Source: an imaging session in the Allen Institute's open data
# When a looped film ended, inhibitory cells near the surface of visual cortex surged

A running mouse watched the same 81-second film twenty times in a row. Then, without a pause, different films began. Most inhibitory neurons in its primary visual cortex carried on at about their old level. But a small set of cells near the cortical surface brightened by about a third within seconds and stayed high for seven minutes, while another set, scattered across depths, dropped by a fifth. The median change was 2%, so an average over inhibitory neurons would have missed the event almost entirely.

The shift happened once, in one mouse, and its cause is open. It fits a wider picture from this session: nearly all the inhibitory cells followed the looped film, most rose and fell together, and small minorities moved against the rest.

## The circuit and the experiment

Other work has divided cortical inhibition among a few families of cells. Parvalbumin cells inhibit the cell bodies of excitatory neurons. Somatostatin cells inhibit their dendrites and also inhibit other interneurons. VIP cells mainly inhibit somatostatin cells. Neurogliaform cells, many of them in layer 1 and marked by the gene Ndnf, give slow inhibition to the dendritic tips where feedback from other areas arrives. Which family is active therefore helps decide which inputs an excitatory cell listens to.

Here all these families could express the calcium indicator jGCaMP8s, and none carried a distinguishing label. Every cell-type name attached to a group below is a guess. Eight planes, each 400 µm square, were imaged about 9.5 times a second at nominal depths of 34 to 322 µm, from layer 1 to about the bottom of layer 2/3. They held 546 cell bodies, not counting cells at the image edge or probable duplicates. The focus drifted by 11–15 µm over the session, so abrupt changes in a cell's brightness are more trustworthy than slow ones.

The mouse, a five-month-old female at the Allen Institute, watched passively, with no task. It saw 28 films once each (26 minutes), then the looped film (27 minutes), then 27 more films once each (24 minutes). "New" below means not shown earlier that day; what it had seen on earlier days is unknown. The pictures themselves were not available, and neither was pupil size. Film times are corrected for a two-second offset in the log, after which the cells' response to a change of film reached half height in 0.14 seconds.

## 1. Superficial cells surge when the loop ends

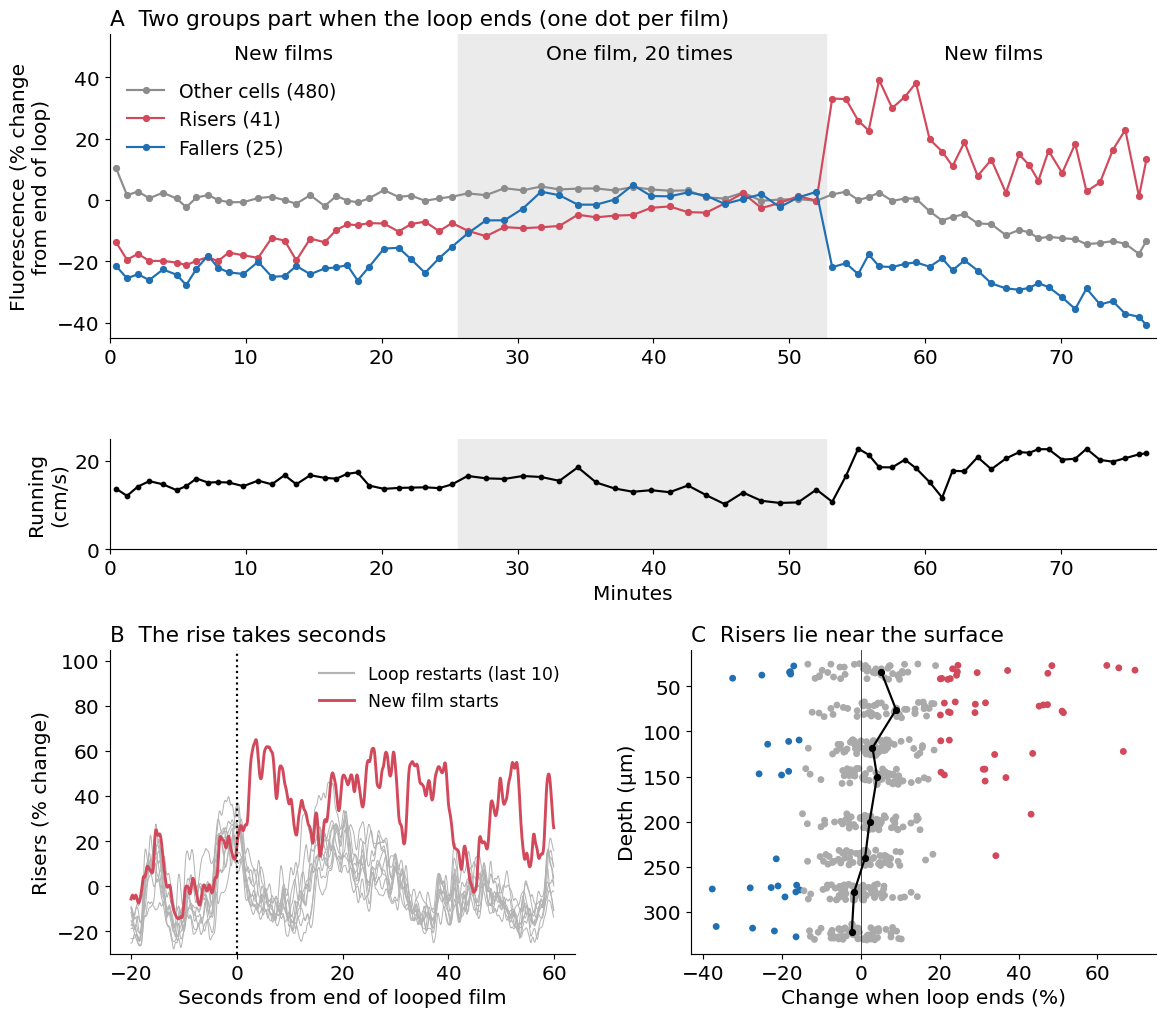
Between the last four minutes of the loop and the next four minutes, 41 cells (7.5%) brightened by more than 20%. Call them risers. Their median gain was 31%. They made up 22% of the cells in the top two planes (28 of 126), but only one of the 212 cells at 240 µm or deeper. At 59 other film boundaries, the top two planes never held more than four such cells.

As a group the risers peaked within about four seconds of the switch. They stayed 23–39% above their late-loop level through eight successive films, lasting 7.1 minutes. They then settled to 1–23% above it, though a general dimming late in the session contributed to that decline. Their quiet moments rose more than their peaks (32% against 18%), as if they had gained a steady drive or lost a steady brake.

Running does not explain the onset. In the first 81 seconds the mouse slowed, from 13.5 to 11.4 cm/s, while the risers were already up 39%. It sped up only about a minute and a half later, and the gain was about a third at every running speed. The focus moved less than 1 µm across the switch. The neuropil, the mesh of fine processes around each cell, brightened by just 3%, whereas the risers gained 24% even with that background left in. Nor were they simply chance extremes: cells picked from the 81 seconds on either side of the switch were still up 22% in separate, flanking stretches.

The obvious reading is novelty, and there is precedent. VIP cells in visual cortex are driven by novel images and suppressed by familiar ones (Garrett et al., 2020, eLife). Yet two results go against a simple version of it. The risers did not clearly fade as the film became familiar. Their gentle upward slope in the figure probably reflects cells drifting into focus, since cells chosen for an abrupt step alone had no clear trend over the loop. And the equally new films before the loop had not raised them. They dipped only 2–3% when the loop began and, allowing for drift, were roughly a quarter brighter just after it than just before it.

Three explanations remain. The risers may respond to the break in a long-established pattern, perhaps through feedback or acetylcholine arriving in layer 1. They may follow a general rise in arousal, of which the later, faster running would be another sign. Or those eight films may simply have contained pictures that they prefer. A cell's preferences among the looped scenes predicted its step at the exit (correlation 0.69 in held-out cells), which fits an effect of content but also fits a cell type with distinctive tuning. Depth suggests that the risers are neurogliaform or superficial VIP cells.

## 2. Other cells build up during repetition and then let go

Twenty-five cells (4.6%) dimmed by more than 15% when the loop ended, by a median of 20%, or 11% with the neuropil left in. These fallers lay at almost every depth, with 12 in the deepest two planes and six in the topmost.

Although they were singled out by the end of the loop, they had also behaved differently at its start. Between the first showing and showings three to six they gained 10%, against 1% for other cells, and 21 of the 25 rose. About 6% remained after allowing for each cell's slow drift, and running speed was nearly constant over that stretch. They reached a plateau by about the fifth showing and held it for twenty minutes. With the first new film they dropped back to about their level before the loop. Steady drift of the focus would not reverse so abruptly.

The population as a whole did not habituate. From the first five showings to the last five, the median change was 1% in brightness and 2% in the size of film-driven swings.

Somatostatin cells in layer 4 of visual cortex become more active as a grating grows familiar over days, and are less active for a novel one (Hayden et al., 2021, Journal of Neuroscience). The deeper fallers could be showing a version of this that takes minutes, perhaps through strengthening of the excitatory synapses that the film uses repeatedly. The six in layer 1, where somatostatin cell bodies are rare, are probably another type.

This evidence is weaker than that for the risers. Six of the 59 other boundaries, all during the late general dimming, produced as many dimming cells. The fallers were also already 10% up on the first showing, before the film had been repeated, and had begun to climb during the two films before it. Preference for the film's content and slow changes of state may account for much of their behaviour.

## 3. Risers and fallers were already opposed during the loop

No two showings evoked quite the same activity, and these departures from the average suggest which cells share inputs. Most inhibitory cells fluctuated together. The risers did so especially strongly: pairs in different planes had a median correlation of 0.23, against 0.14 for other bright cells in the upper planes.

The fallers went the other way. When the risers were more active than usual for a given scene, the fallers tended to be less so. Single pairs were only faintly opposed (median −0.05), but the two group averages had a correlation of −0.27, negative in 15 of the 16 middle showings and unchanged after allowing for running. Random sets of cells from the fallers' depths always correlated positively with the risers, at 0.36 to 0.73. The negative sign does depend on subtracting the neuropil. With it left in, the correlation was +0.15, still far below the 0.93 between the patches of neuropil around the two groups.

The end of the loop may thus have tipped a balance that was already in play with the pictures held constant. In auditory cortex, somatostatin cells strongly inhibit layer 1 Ndnf cells and receive weaker inhibition in return (Abs et al., 2018, Neuron). Somatostatin and VIP cells also inhibit each other. Either circuit could produce this seesaw, but so could an arousal signal with opposite effects on two unconnected groups.

## 4. Almost no cell ignores the film

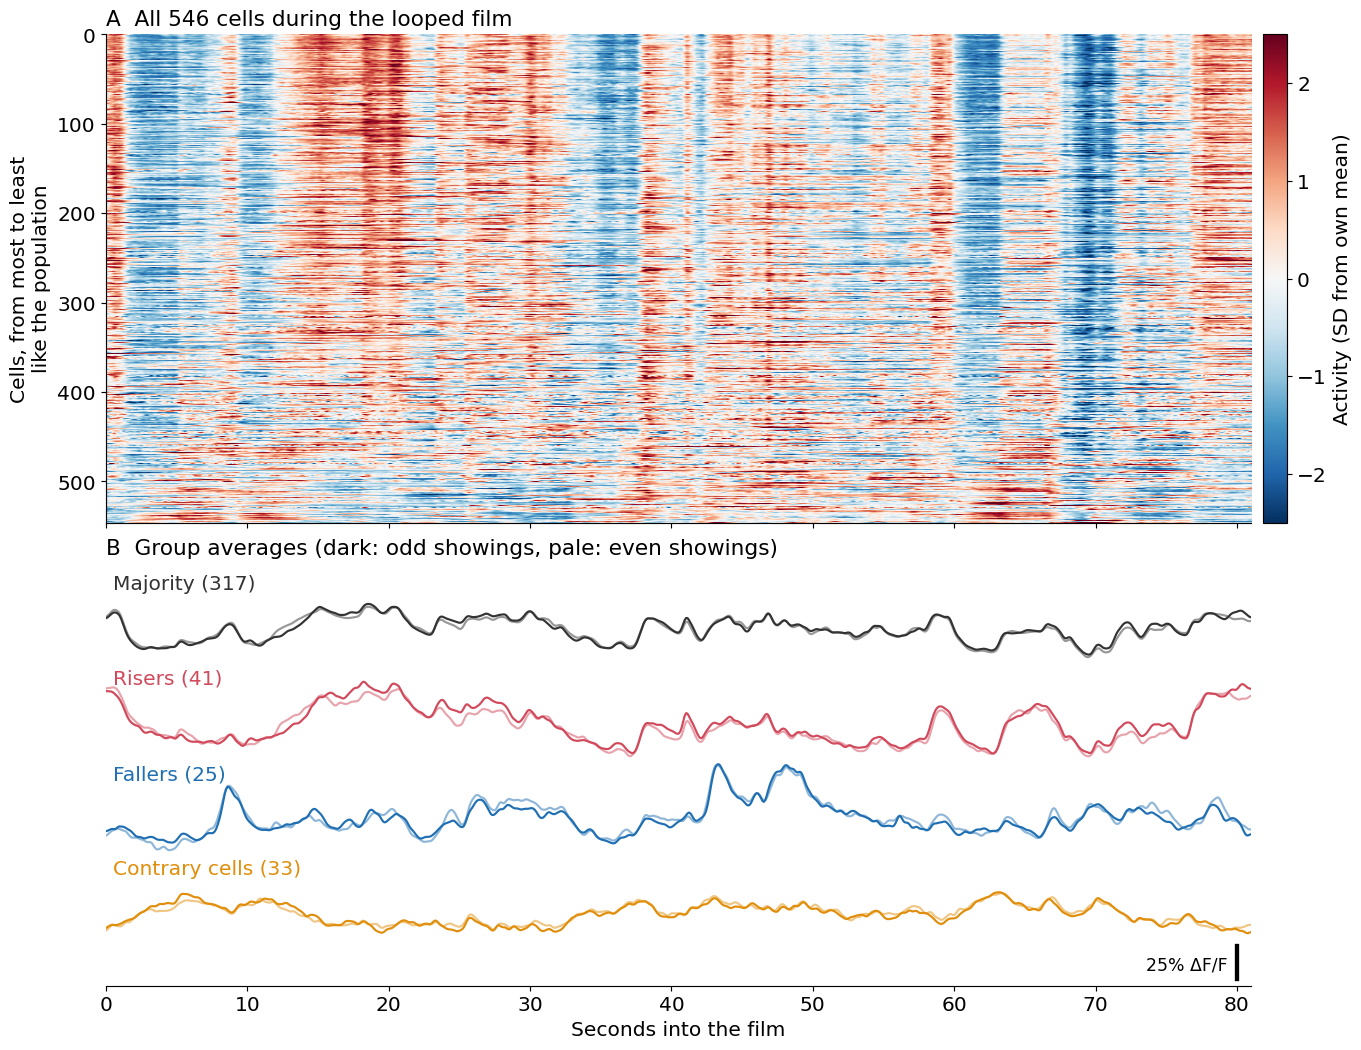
Of the 546 cells, 545 repeated their response to the looped film more closely than time-shifted showings would allow. For the median cell, two single showings correlated at 0.42, and for the population average at 0.73. Reliability had no steady trend with depth. The median was still 0.31 with everything resembling the local neuropil removed.

There was no convincing class of unresponsive cells. Only 43 had reliability below 0.1, and 38 of these were barely brighter than their surroundings. Among 360 clearly bright cells, just three were that unreliable. Cells too silent to be seen at all would, however, have been missed.

A majority of 317 cells (58%), including 26 of the risers, tracked the population's average time course with a correlation above 0.5. They swelled together and fell together into lulls several seconds long. Yet the strongest shared pattern held only 35% of the repeatable variance, and ten patterns were needed to reach 84%. The fallers, for instance, peaked at about 43 and 48 seconds, moments that were unremarkable for the majority.

These differences carry information. From a single showing, the pattern across cells identified which of the film's 81 seconds was on screen 82% of the time, where chance is about 1%. Fifty random cells achieved 72%. The population average alone achieved 6%. Neighbours were only slightly more alike than distant cells, with response correlations of 0.26 at 20–50 µm and 0.22 beyond 300 µm.

The likely mechanism is that each interneuron pools many nearby excitatory cells, which gives the common swell, but pools them with its own biases. Inhibitory cells here report which scene is present as well as how strongly the cortex is driven.

## 5. A contrary minority climbs during the lulls

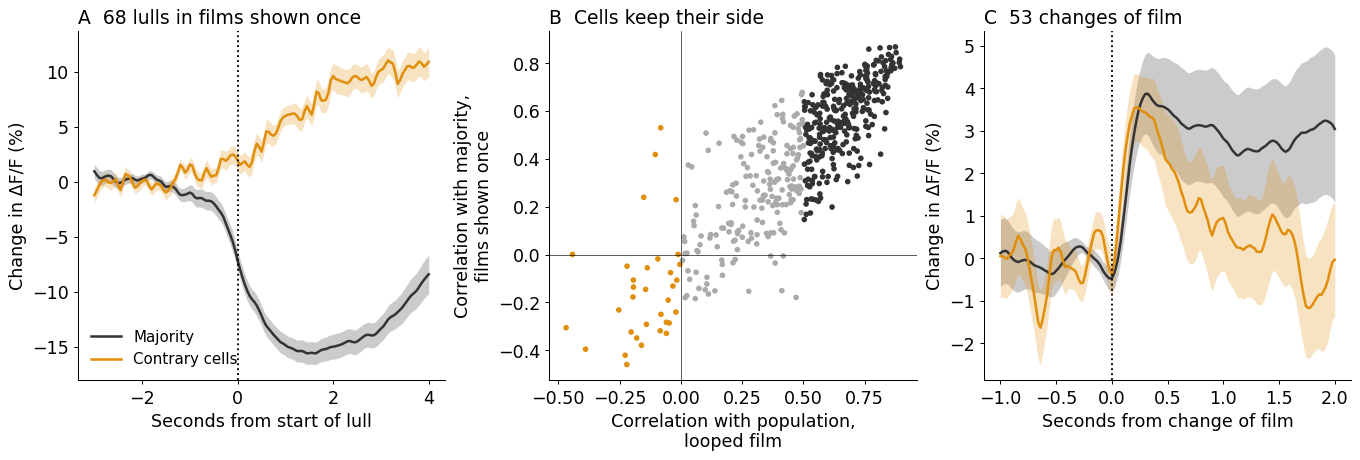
Thirty-three cells (6%), found in every plane, correlated negatively with the population during the looped film. Eight of them were also fallers, and none was a riser. They were as reliable as other cells (median 0.49). Their opposition was usually mild, and they formed the tail of a continuum.

A cell's position on that continuum carried over to entirely different films (correlation 0.85 across cells), and 27 of the 33 remained negative. The films shown once contained 68 lulls, in which the majority stayed in the lowest fifth of its range for at least 2.5 seconds. The contrary cells rose in 59 of them. The majority lost 16% of baseline fluorescence (ΔF/F) and bottomed out at 1.5 seconds. The contrary cells gained 11%, reached half height nearly a second after the majority's half-fall, and went on climbing until about three seconds.

Subtracting too much neuropil could create such a mirror image, and with no subtraction the group's gain shrank to about 5%. Nineteen of these cells rose significantly in lulls, and ten still did with no subtraction, while the neuropil around them dimmed by 6%. At least that core is real.

The slow climb suggests release from inhibition in cells that have a standing drive of their own. Two known candidates fit. Interneurons of the Sncg family are uniformly suppressed by visual stimuli (Bugeon et al., 2022, Nature), and VIP cells prefer weak stimuli and are suppressed by high contrast (Millman et al., 2020, eLife). That the lulls are dull or low-contrast passages is a guess; the mouse also slowed in them, by about 2 cm/s.

## 6. A change of film briefly recruits both sides

Across 53 changes from one new film to the next, 124 cells (23%) responded with a consistent increase and only one with a consistent decrease. The average response was small, about 4% of baseline fluorescence, and peaked at 0.3 seconds. The contrary cells joined in, with a peak of 3.5% at 0.2 seconds, so they may receive the same fast excitation as their neighbours. They seemed to fade sooner than the majority, but the later response varied too much from film to film to be sure.

The seven seconds or so at each end of the session, when the screen was presumably blank, separated the groups again. Two-thirds of all cells were dimmer in both periods than during the adjacent minute of film, including 39 of the 41 risers. The mere ending of a stimulus was therefore not enough to excite the risers. The majority fell 10% after the last film, with no sign of a collective off response.

Of the contrary cells, 27 were brighter before the first film than during it, and the group's median difference was 20%. Only 19 rose after the last film, with a median difference of 4%. These are single brief episodes, but they broadly agree with suppression by visual input.

## 7. The film paces the mouse, but running explains little of the cells' activity

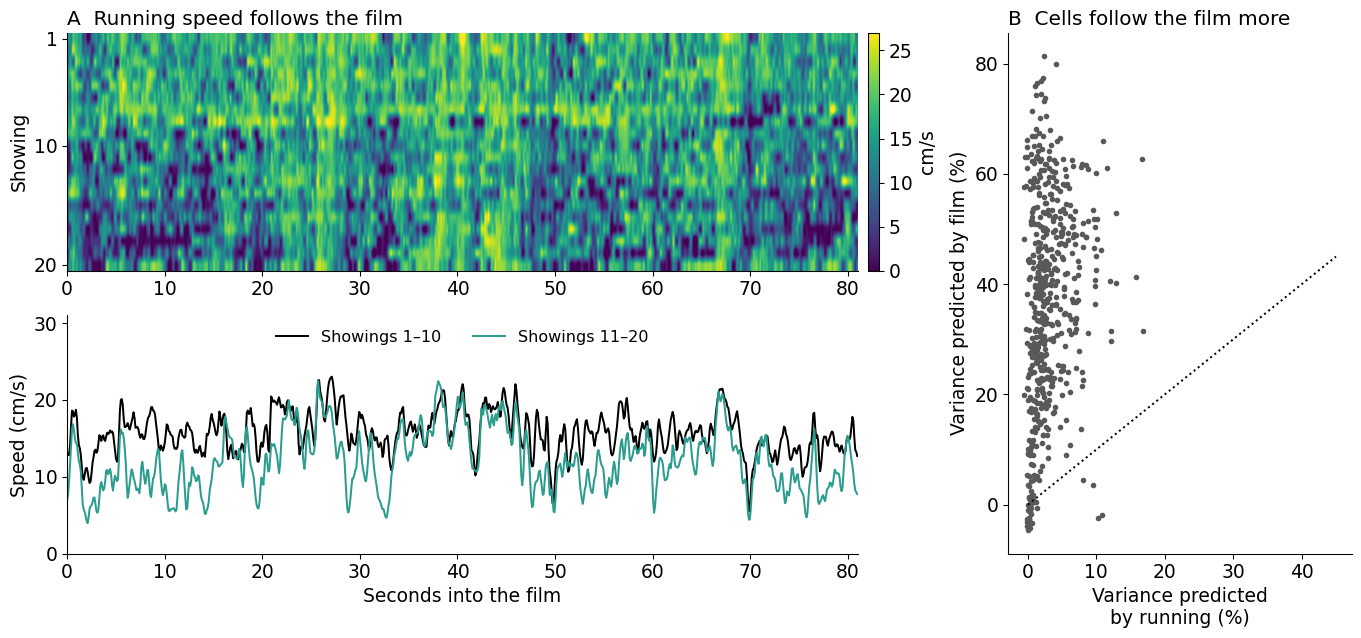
This mouse hardly stopped. Momentary pauses aside, it was moving 99% of the time, averaged 16 cm/s and covered about 730 metres. Unexpectedly, it sped up and slowed down at the same moments of the looped film, although nothing rewarded it for doing so. Its average speed ranged from 5 to 23 cm/s depending on the moment. Single showings correlated at 0.22, where time-shifted ones never exceeded 0.03, and the speed profiles of the first and last ten showings correlated at 0.69.

The pattern was already present on the first showing, which correlated at 0.50 with the average of the rest. It was therefore not learned during the loop, and may be a reflex to visual motion or sudden change.

This raises the possibility that the cells' film responses were really running responses, since locomotion raises the activity of all three main interneuron families during visual stimulation (Pakan et al., 2016, eLife). The data say otherwise. On held-out showings, the moment in the film predicted 38% of the median cell's variance and running predicted 2%. Adding running to the film gained half a percentage point.

Running did have a widespread, weak influence. When the mouse ran faster than usual for a scene, 48% of cells were significantly more active and 5% less so, with a median correlation of 0.10. The risers were no more sensitive than other cells. The familiar large effect of locomotion is probably a contrast between rest and movement, and this mouse stayed on one side of it almost throughout.

## What this adds up to

In this almost continuously running animal, inhibitory cells in upper visual cortex followed what was on the screen far more than they followed running speed. Over seconds, a majority followed the film together while a small minority filled its lulls. When repetition ended, most cells barely changed while two small groups moved in opposite directions for minutes.

If the risers and fallers are the cell types that their behaviour suggests, that trade would change which kind of inhibition reaches the dendrites of excitatory cells just when the world stops being predictable. That is a hypothesis. Testing it would take molecular identities for these cells, a measure of arousal, and the same films shown both before and after a loop.

